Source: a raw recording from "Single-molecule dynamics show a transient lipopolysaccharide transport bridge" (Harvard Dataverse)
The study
The authors image single labelled subunits (LptA, B, C, D or E) of the machine that carries lipopolysaccharide (LPS) from the inner to the outer membrane, in bacteria inferred to be live Escherichia coli. Fast recordings (0.1 s per frame) are for tracking; slower ones (0.5-1.3 s) are for spot lifetimes. Some other recordings change LptC or LptA expression or inhibit LpxC.

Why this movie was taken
It is one of several lifetime recordings of untreated cells. Grey shows fluorescently labelled LptC, the inner-membrane-anchored subunit (tag and dye unknown). TIRF lights only the side of each cell next to the coverslip; cell outlines are not shown. No stimulus is recorded. There are 150 frames 0.50 s apart (0-74.8 s), the start of a 200 s recording; exposure is unknown. The single panel is a spot-rich 30.7 µm square crop, enlarged 2x to 0.080 µm per pixel, lightly smoothed, with a static smooth background subtracted and fixed contrast; the brightest objects saturate. Bleaching and drift are uncorrected. Spots are diffraction-limited and can also vanish by bleaching, blinking or leaving the lit zone; some may be dye stuck to the glass. Brightness and spot counts cannot be compared between movies.

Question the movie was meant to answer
How long do individual LptC spots stay visible in untreated cells, and do they keep their position while visible?

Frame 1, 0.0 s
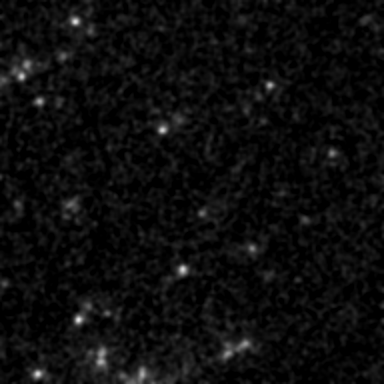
*Escherichia coli* makes LPS at its inner membrane but needs it on the cell surface, so seven Lpt proteins carry it across the periplasm. In the established model, the ATPase LptB powers LptF and LptG to pull LPS out of the inner membrane. LPS then passes along joined β-jellyroll domains, from LptF to LptC to LptA to the outer-membrane translocon LptDE. LptC, labelled here, is held in the inner membrane by one helix and docks LptA.

The experiment asks how long LptC stays in one place. LptC in a complete bridge should be nearly immobile, because it is tied to the slow outer membrane. Free LptC or LptB₂FGC should diffuse several hundred nanometres in half a second, which would smear its signal if the exposure is long.

At the start, some LptC is concentrated enough to form compact, diffraction-limited spots. Several stand alone, and others sit within a micrometre or two of each other, probably in the same cell, though no outlines confirm this. Fainter, diffuse patches beside some spots could be mobile LptC, out-of-focus molecules or cell autofluorescence. The sharp spots are candidates for bridge-bound LptC, but one frame shows neither immobility nor lifetime, and dye stuck to the glass would look the same.

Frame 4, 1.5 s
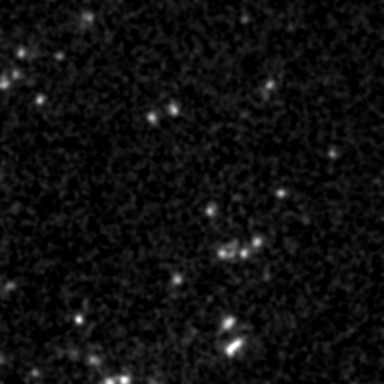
LptC now separates into molecules that hold still and molecules that keep moving or come and go. At least four of the starting spots stay in place in every frame across 1.5 s. Free inner-membrane LptC would probably have moved several hundred nanometres in each 0.5 s, so these molecules are held, plausibly by a bridge to the outer membrane, although dye on the glass would also stay put.

One LptC at the centre is harder to explain as pre-existing glass-bound dye. At 0.0 s only a fainter signal lies about 0.5 µm from its site; by 0.5 s the signal is at the site and smeared, and then it keeps its position to within about 0.2 µm. It could be a diffusing LptC being captured, or a dye recovering from a blink while another was lost. Another spot shifts about 0.9 µm in the first half second, then holds, which suggests movement followed by capture, unless a second molecule replaced the first.

Elsewhere, a neighbouring pair changes arrangement, and a row of spots about 3 µm long emerges by 1.5 s, probably several LptC molecules in one cell. Some early spots have gone, but unbinding cannot be told from bleaching or blinking.

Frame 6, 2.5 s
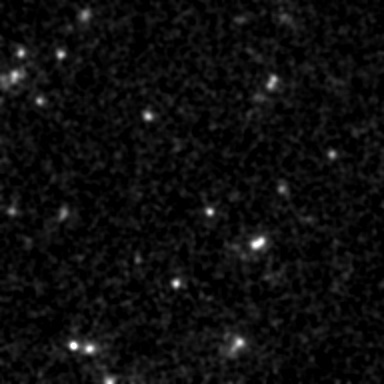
LptC is exchanging between held and mobile states, or is simply lost from view, while a subset stays put. At least four molecules keep their position from 1.5 to 2.5 s, which still favours bridge binding or glass-bound dye over free diffusion.

The three-micrometre row collapses within 0.5 s. LptC at one end holds its place and shines brighter, then elongates, as if a second molecule had joined it within a few hundred nanometres. The other members leave only a faint haze. Near-simultaneous bleaching of several dyes is less likely than LptC moving on, so most of that row was probably mobile or briefly paused.

Toward the lower left, one LptC dims in place, then vanishes, while a second appears about 2 µm away and stays for both later frames. They overlap at 2.0 s, so this looks like loss plus a separate arrival, not one clear hop. Capture could explain the arrival, but so could recovery from a blink.

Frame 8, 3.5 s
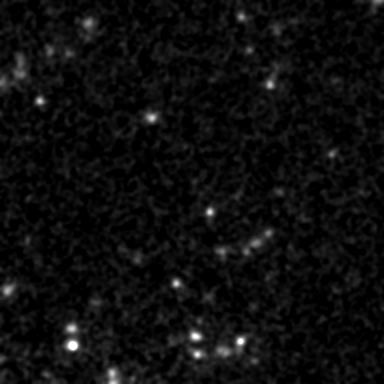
LptC keeps sorting into a held minority and a restless majority. Five isolated molecules stay within about a spot width from 2.5 to 3.5 s, extending dwell times that suit bridge binding or glass-bound dye.

The elongated LptC signal in the former row cell dims and smears by 3.0 s, then faint spots spread over about 4 µm at 3.5 s. Redistribution of diffusing LptC explains most of this better than bleaching alone. One of the faint spots still lies within about 0.1 µm of the bright site, so one molecule may have stayed there while its partner moved on, or the place was revisited; the dimming means I cannot call it a lasting bridge.

At lower left, one bright LptC stays fixed while a companion 1.3 µm away vanishes, and another spot appears on a different side a second later. This could be one mobile molecule in the same cell, or two. Near the bottom, a new LptC appears by 3.0 s and remains within roughly 0.3 µm at 3.5 s, a possible capture. Two upper-left molecules fade to haze, so release, bleaching or blinking all remain possible.

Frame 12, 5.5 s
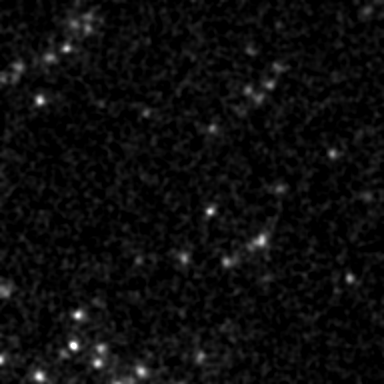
LptC binding now looks finite for at least one molecule, while four others keep their positions throughout. In the lower middle, an isolated LptC sits nearly still until 4.5 s. By 5.0 s only a faint trace remains there, and an elongated signal lies about 1.3 µm away, staying nearby at 5.5 s. This suggests release, brief diffusion and a second pause; bleaching plus a separate arrival remains possible.

At lower left, the companion of the fixed LptC behaves similarly. It trails a faint streak at 4.5 s, then moves roughly 1.4 µm in that direction and holds, supporting one mobile molecule.

Near the bottom, a bright LptC cluster forms at 4.0 s and disperses within 0.5 s, so it was probably a transient encounter of mobile molecules. One neighbour holds its position while flickering, so brightness alone does not report binding. The upper-central LptC instead fades with little displacement, leaving bleaching and release indistinguishable. A new LptC at right stays put from 5.0 to 5.5 s, a possible capture.

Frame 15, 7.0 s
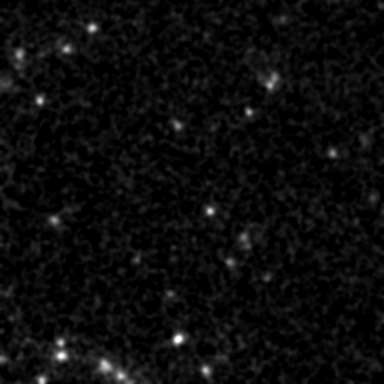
LptC keeps trading between held and mobile states, and a smear-then-refocus sequence now supports real movement. Right of centre, the elongated LptC signal condenses at 6.0 s, breaks into faint streaks at 6.5 s, then gathers into dim spots at 7.0 s, one about 1.4 µm and another about 3 µm away. Bleaching cannot move signal, so the likeliest account is diffusing LptC pausing again, although blinking or different molecules could contribute. The lower-middle LptC that left its site at 5.0 s is itself lost by 6.0 s.

In the upper left, a loose group thins to one LptC that keeps its place from 6.0 to 7.0 s, while its neighbours vanish. This could be capture by an Lpt bridge, with the others moving away or bleaching. At lower left, a bright LptC leaves its site after 6.0 s, and another appears nearby by then and holds for a second; this is turnover, but not proof of a single hop.

The centre, right and two upper-left molecules stay put, as do two dim ones, so dimness does not imply mobility.

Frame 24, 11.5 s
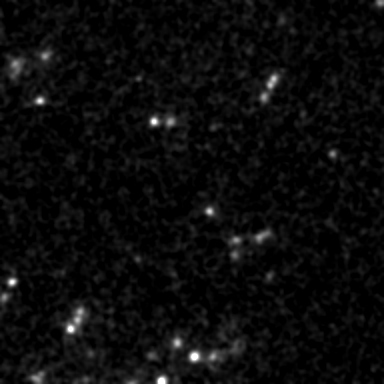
LptC continues to turn over, while the centre molecule, the right one and the lower of the upper-left ones keep their positions to 11.5 s, favouring a bridge-bound or glass-bound state. The topmost upper-left LptC is still bright at 8.0 s and gone at 8.5 s; with no new signal nearby, single-step bleaching is as plausible as release.

The upper-central LptC gives better evidence for mobility. It holds from 8.0 to 9.0 s, joined by a neighbour a micrometre away. That cell then shows an elongated smear at 10.0 and 11.0 s, which sharpens into two spots at 11.5 s. Bleaching cannot do this, so two or so LptC molecules probably diffused and paused again.

One dim LptC nearly disappears at 8.5 s and returns in place, so a brief gap need not mean release. At the left edge, LptC stays put from 8.0 s while brightening, a possible capture. The large bright LptC near the bottom is lost by 8.0 s, leaving a dimmer one about 0.5 µm away that then persists.

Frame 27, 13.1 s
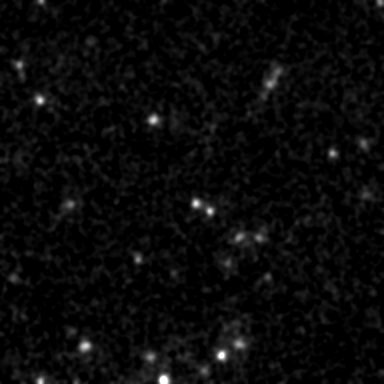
LptC keeps splitting between long holds and brief pauses, and two cells now hold both behaviours side by side. The centre molecule stays fixed while a second LptC arrives about 1.2 µm away, faint at 12.0 s and bright by 13.1 s. That newcomer still creeps roughly 0.6 µm, so it looks slowed or confined rather than firmly bridge-bound. In the upper-central cell one LptC holds throughout while its partner fades to haze, through diffusion or bleaching. The right and upper-left holdouts also stay put.

Near the bottom, a bright LptC elongates, spreads into faint streaks by 12.6 s, and sharp spots return at 13.1 s, one of them about 2 µm away, again favouring diffusion and pausing over bleaching. At lower left, the three-spot row shrinks to one, then a bright LptC appears over 2 µm away, but a faint signal was already there, so a single hop is unproven.

The left-edge LptC, which I called a possible capture, dims and is missing at 12.6 s after about 4.5 s in place. A faint signal is back within 0.2 µm at 13.1 s, so a blink or rebinding is as possible as release.

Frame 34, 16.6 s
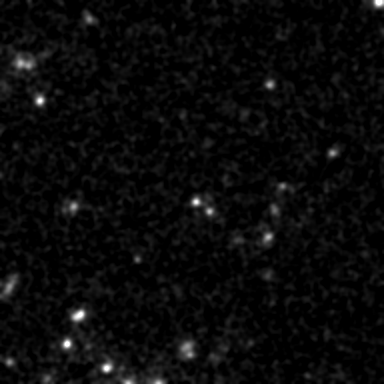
LptC in the centre cell now looks held at both sites, so my reading of the newcomer as merely slowed needs correcting: it and its neighbour each stay within about a spot width for 3.5 s, long enough to suit bridge binding. The right and upper-left holdouts also persist.

The upper-right cell has a further long resident: one LptC has kept its place there, to within about 0.2 µm, in every frame since 0.0 s. A mobile neighbour streaks beside it at 13.1 s and merges with it as the site peaks in brightness at 14.1 s, after which the signal returns to its usual level. This fits a passing second molecule rather than a new capture. By contrast, the well-held upper-central LptC vanishes between 13.1 and 13.6 s without returning, so bleaching and release remain indistinguishable.

At lower left, a bright LptC is missing at 14.6 and 15.1 s but back in place at 15.6 s, through blinking or reoccupation, so gaps could shorten measured lifetimes. Near the bottom, LptC spreads into a roughly 3 µm streak at 15.1 s, refocuses brightly at 15.6 s, then fades within 0.5 s. That is probably a brief encounter of mobile molecules rather than lasting bridge assembly.

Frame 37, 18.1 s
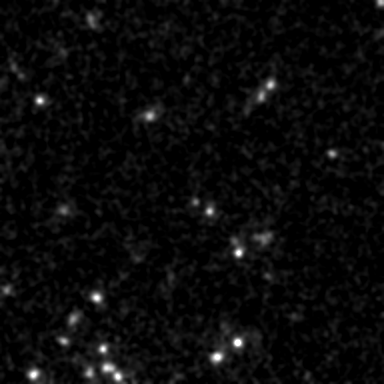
LptC keeps holding at a few sites while mobile molecules regroup around them. The remaining upper-left holdout, the right one and the lower member of the centre pair stay in place. The upper centre molecule dims sharply by 18.1 s but leaves a trace at its site, so partial bleaching or a blink explains this at least as well as release.

In the cell right of centre, LptC brightens at 17.1 s, spreads into a faint streak at 17.6 s, then a sharp spot appears over 2 µm away. Near the bottom, haze sharpens into two spots about 2 µm apart by 17.6 s, and both remain at 18.1 s. Diffusion followed by pausing is likely in both places, but half a second is too short to call either a bridge.

In the upper-right cell, the LptC that has held since the start stays fixed while a second, with a faint tail, appears 1.3 µm away, so a mobile molecule probably shares that cell.

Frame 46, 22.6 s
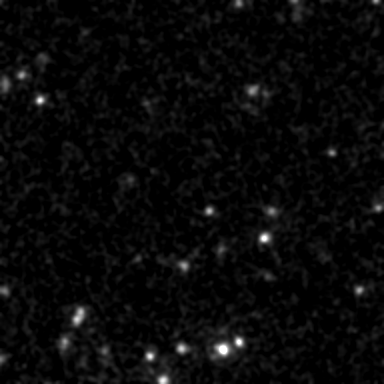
LptC keeps three long-lived positions, at the upper left, right and centre, while other sites empty and refill. The centre partner disappears by 19.1 s without returning; its earlier dimming leaves bleaching or release open. In the upper-right cell, the LptC that had held since the start is faint at 19.1 s and gone by 19.6 s. That hold therefore lasted about 19 s and ended within a second, while a dim signal sits over a micrometre away, so release with movement and bleaching beside a separate molecule both fit.

Near the bottom, one of the two regrouped molecules has now stayed put for 5 s, supporting capture, while neighbours rearrange within about 2 µm and merge into a bright spot by 22.6 s. This is more likely mobile LptC converging than one lasting complex.

In the cell right of centre, haze condenses by 19.1 s, almost vanishes at 20.1 s, and brightens again nearly in place. A lower-middle LptC shifts roughly 0.9 µm by 19.6 s, disappears, then signal returns at that second position by 22.6 s. Blinking or rebinding at a favoured site could explain both, so one disappearance need not mark the end of binding.

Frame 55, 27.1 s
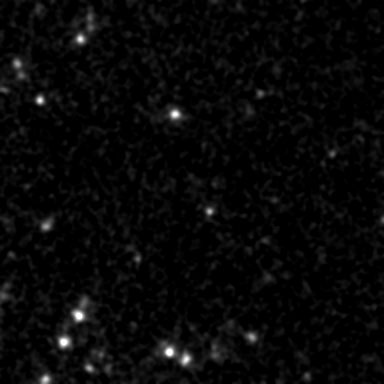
LptC keeps its three long-lived sites, at the upper left, centre and right, although the right one has dimmed, while elsewhere newcomers arrive and settle briefly. In the upper-central region, LptC appears by 24.1 s and holds until 26.1 s; by 27.1 s that site is empty and a bright signal lies about 1.9 µm away. Release after a short pause fits, as does loss plus a separate arrival.

Near the top left, LptC appears at 25.1 s and stays put for 2 s while neighbours form a transient row and fade to haze, a possible capture among mobile molecules.

Near the bottom, the merged spot splits into two by 23.1 s, supporting brief convergence. Its neighbour holds and brightens until 25.6 s, then dims and is lost by 27.1 s.

At lower left, one LptC stays put despite large brightness swings. A dim lower-middle LptC also holds throughout, while its neighbour vanishes at 25.1 s, returns within about a spot width, then fades. Blinking or rebinding could explain that gap.

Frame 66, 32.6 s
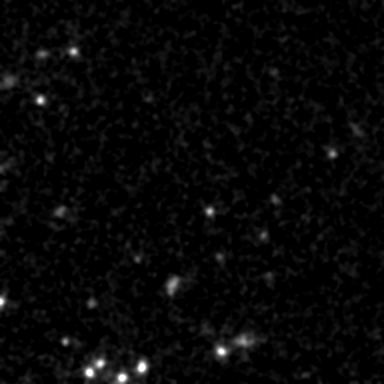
LptC keeps three long-term holds, at the upper left, centre and right, and the right one brightens again, so its earlier dimming did not signal release.

The newer holds prove shorter. The LptC I called a possible capture near the top left is gone by 28.1 s; faint streaks and shifting spots then occupy that area, so mobile molecules remain. In the upper-central region, LptC is lost by 28.1 s, but signal returns at 30.6 s, sits close to the old site at 31.6 s, then disappears.

In the lower middle, haze at 30.1 s condenses into a bright LptC spot, shifts about 0.7 µm with a faint tail by 31.6 s, then elongates. This looks like a pause by diffusing LptC, not a stable bridge.

At lower left, the fixed LptC dims sharply after 30.6 s without moving, which partial bleaching of several dyes, or loss of a co-localised molecule, would explain. Nearby, four sharp spots form by 32.6 s, too recently to call bound. The dim lower-middle LptC fades, then reappears in place, again suggesting blinking or rebinding.

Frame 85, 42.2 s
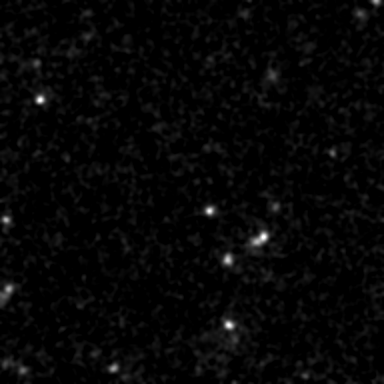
LptC keeps the upper-left and centre sites for over 40 s, which suits a lasting bridge or glass-bound dye. The right one dims to less than half its usual brightness near 40.7 s but never leaves its place, so dye fluctuation is likelier than release.

Two older holds end. The dim lower-middle LptC, in place since about 2 s with short gaps, is gone by 38.2 s, and the fixed lower-left one, in place since about 16 s, is gone by 40.7 s. Neither returns by 42.2 s, leaving bleaching and release open. The four neighbouring lower-left spots disappear by 34.1 s and new groupings follow, so they were probably mobile LptC pausing.

The elongated lower-middle LptC sharpens by 35.6 s, shifts over a micrometre by 37.1 s, holds from 39.2 to 40.2 s, smears at 40.7 s, refocuses brightly at 41.2 s and is lost by 42.2 s. This stop-and-go suits diffusion with pauses. Near the bottom, LptC vacates one site around 37.1 s but occupies it again by 39.2 s, through rebinding or blinking. Right of centre, two LptC signals less than a micrometre apart persist from 40.7 to 42.2 s, a possible double capture.

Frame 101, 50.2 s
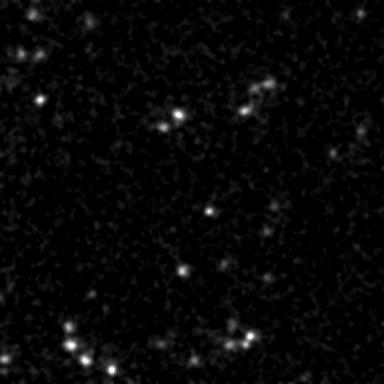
LptC keeps its upper-left, centre and faint right-hand holds to 50 s, while mobile molecules gather around newer, shorter ones. Right of centre, my possible double capture only half holds up. One of the pair stays within about 0.3 µm until 46.2 s, dimming around 43.7 s and brightening again at 44.7 s, whereas its partner is lost. Two spots 1.3 µm apart at 48.7 s then give way to faint traces, so one LptC was probably held for about 6 s in a cell where others pause repeatedly.

In the upper-central region, LptC remains within a few hundred nanometres from 46.2 to 50.2 s, a possible capture, while a partner is seen only intermittently. At lower left, one LptC keeps its site for about 7 s, dimming and then brightening. Its neighbours form a cluster by 47.7 s, in which two positions persist to 50.2 s.

Near the bottom, LptC converges into one bright spot at 46.2 s, then separates, but one position persists from 47.7 s. In the lower middle, LptC stays within about 0.5 µm from 44.7 to 47.2 s and has gone by 47.7 s. Faint signal about 1.8 µm away at 48.2 s is followed by a bright spot roughly 1.3 µm from the old site at 50.2 s, fitting release and recapture or a separate arrival.

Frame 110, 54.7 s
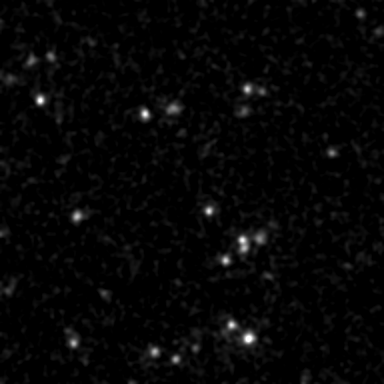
LptC keeps its upper-left, centre and right-hand holds to 54.7 s; the right one brightens again in place at 51.2 s, strengthening the case that its dimming was blinking. Elsewhere, mobile LptC produces repeated new pauses.

Right of centre, faint LptC signals are reduced to a short streak at 51.7 s, then spread into several spots. One settles by 53.2 s and keeps its place to 54.7 s, while another condenses nearby from haze. In the cell above them, a smear at 51.7 s gives way to an LptC that holds from 52.2 s. Both sequences fit diffusion then capture, though the holds are still short.

Two earlier candidates weaken. The upper-central hold ends by 51.7 s and its cell later shows two spots elsewhere, while the lower-middle LptC elongates, smears and is lost by 53.2 s. At lower left, the brightest LptC dims sharply after 52.2 s and its neighbour fades, so bleaching or release remains possible. Near the bottom, one position has persisted for 7 s, within about a spot width, as neighbours come and go.

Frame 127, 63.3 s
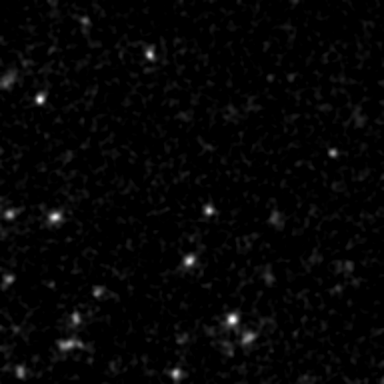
LptC keeps its three long holds, at the upper left, centre and right, past 63 s. The lower-right LptC near the bottom does not remain one continuous hold: its site is reduced to faint traces at 55.2 s. Signal then uses two places about 0.5 µm apart, first mainly one, then both from 58.7 to 60.7 s, then mainly the original one until it dims at 63.3 s. At least two LptC molecules are present while both are lit, so reoccupation by different molecules explains this better than a single lasting bridge.

The settled LptC right of centre no longer looks bridge-bound: its group is already reduced to one spot and haze by 56.2 s. In the cell above, LptC holds its site from before this interval until 60.2 s, then dims in place and is gone by 61.2 s. At the top-right edge of the field, another LptC that had stayed put since about 40 s at steady brightness disappears between 58.2 and 59.2 s. Both abrupt endings could be release or single-dye bleaching.

In the lower middle, a tailed smear condenses by 59.2 s, brightens, nearly vanishes at 61.7 s, then returns within roughly 0.5 µm, suggesting loose confinement, blinking or recapture. At lower left, LptC focuses brightly at 61.7 s but is a streak about 2 µm long at 63.3 s, favouring brief pausing over stable docking.

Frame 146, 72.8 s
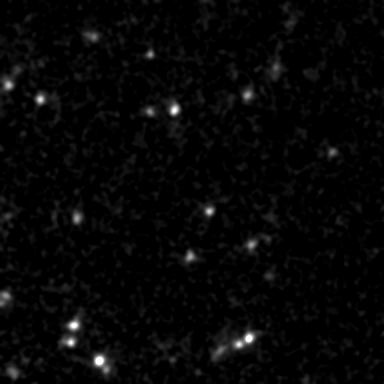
LptC keeps its upper-left, centre and right sites to 72.8 s, while elsewhere it reuses particular places without staying continuously visible. In the lower middle, two spots about a micrometre apart at 65.8 s give way to one by 66.3 s. A very bright, slightly elongated signal follows at 68.3 s and separates again into two spots about 1.6 µm apart by 70.3 s. Two LptC molecules converging and parting explain this better than one dye changing brightness. The signal is nearly lost at 71.3 s, then returns within about 0.5 µm, through a blink, loose confinement or repeated capture.

An upper-central site is likewise occupied until 65.3 s, empty from 65.8 to 71.8 s, then dimly occupied again within about 0.1 µm of the same position. So exact a return favours a dye recovering from a blink, or recapture at one lasting partner, over a chance pause.

The LptC I followed near the bottom is missing at 66.3 s, and later spots scatter over about 0.7 µm, so one continuous bridge is doubtful. Right of centre, LptC signal wanders over more than 2 µm, with a smear at 71.3 s, favouring diffusion. Near the top left, LptC holds from 63.8 to 68.8 s as neighbours come and go, then disappears: a 5 s hold ended by release, bleaching or blinking.

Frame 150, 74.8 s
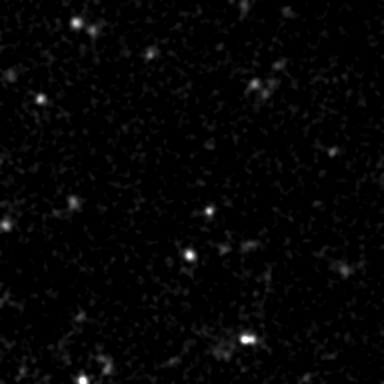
LptC keeps its upper-left, centre and right sites through the last frame. The upper-left and right signals have crept together, by just under 0.1 µm over the whole movie, as does a faint fixed signal right of centre. Slow stage drift carrying objects fixed to the glass, or to cells at rest on it, would do this. The centre LptC departs from that shared creep by a similar distance and was seen arriving, so it is the better bridge candidate; glass-bound dye remains a real possibility for the others.

At left, one LptC creeps about 1.3 µm in small steps over 2 s while staying compact. This suggests an intermediate state, slower than free diffusion yet not bridge-bound. Near the top left, haze shifts, stretches into a streak and resolves into two spots 1.4 µm apart, probably mobile LptC pausing.

Near the bottom, one LptC holds as its neighbour condenses, stays for about a second and vanishes at 74.8 s. The holder then appears double, so the neighbour may have hopped about 2.5 µm, or bleached as another arrived. The lower-middle LptC brightens sharply in place, through dye recovery or a second molecule. The upper-central LptC blurs, refocuses in place by 73.8 s and is lost by 74.8 s, showing again that visible lifetime is not binding time.

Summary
*E. coli* moves LPS from the inner to the outer membrane, in the established model, through a periplasmic bridge in which inner-membrane LptC docks LptA [PMC8727689]. LptC incorporated into a bridge should nearly stop moving, while free LptC or LptB₂FGC should diffuse.

LptC here showed both behaviours throughout. Mobile LptC gave streaks and haze that refocused elsewhere, as at 6.0-7.0 s right of centre and at 12.6-13.1 s and 15.1-15.6 s near the bottom; bleaching alone cannot do this. Many pauses lasted 0.5-2 s. Other holds lasted several seconds to tens of seconds: about 19 s in the upper-right cell (0.0-19.1 s), about 24 s at lower left (16-40 s) and about 19 s at the top-right edge (40-58 s). Upper-left and right LptC sites stayed occupied from 0.0 to 74.8 s, the right one dimming near 40.7 s without leaving. The centre site filled at about 0.5 s, from a signal 0.5 µm away, and stayed occupied to the end. A fourth, faint signal right of centre also never left.

Mobile and paused LptC remained present at the end, but the number of visible spots per frame fell by roughly 30%, mostly in the first half. Bleaching would do this without any change in binding.

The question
This movie answers partly. LptC spots lasted from one frame to at least 75 s. When spots staying within about 0.3 µm are linked, more than 90% of the appearances last under 3 s, but moving molecules are counted repeatedly, so this is not a lifetime distribution. The longest-lived spots kept their position within about a spot width: compare 0.0, 18.1, 50.2 and 74.8 s for the upper-left and right ones, and 1.5-74.8 s for the centre. Shorter-lived spots were mixed. Some stayed put until lost, while others hopped, smeared or crept (5.0-7.0 s, 72.8-74.8 s).

Visible time is not binding time: bleaching and blinking shorten or interrupt it, crowded cells can join different molecules, the recording's ends cut off the longest holds, and glass-bound dye could mimic them. Stillness is not proof of a bridge either: another inner-membrane protein reaching into the periplasm, TonB, is confined within about 0.27 µm in *E. coli* [PMC5147803].

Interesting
1. LptC signal reappears at nearly the same place after absences. One upper-central site was occupied at 55.7-57.2 s, 62.3-65.3 s and from 72.3 s to the end, each time within about 0.1 µm, with nothing visible for about 5 to 7 s between. Lasting partners such as LptDE-LptA could recapture LptC; a blinking dye on a fixed molecule or on the glass is the main alternative. Confidence is low to moderate. Two-colour imaging with LptD, and comparison with randomised positions, would test this.

2. One left-hand LptC creeps about 1.3 µm over 2 s while compact, perhaps in a larger or partly tethered complex. Confidence is low, since several molecules could mimic it. Tracking at 0.1 s, with an LptC mutant unable to bind LptA, would help.

3. The upper-left, right and faint fixed signals creep together by just under 0.1 µm, which slow stage drift would explain. The centre LptC does not follow them: relative to them it moves steadily by about 0.09 µm, and it was seen to arrive. It may sit in a slowly moving or growing cell, held by a bridge, while the others could be on the glass. Confidence is low to moderate, with so few objects. Fiducial beads, cell outlines and fixed-cell controls would test this.

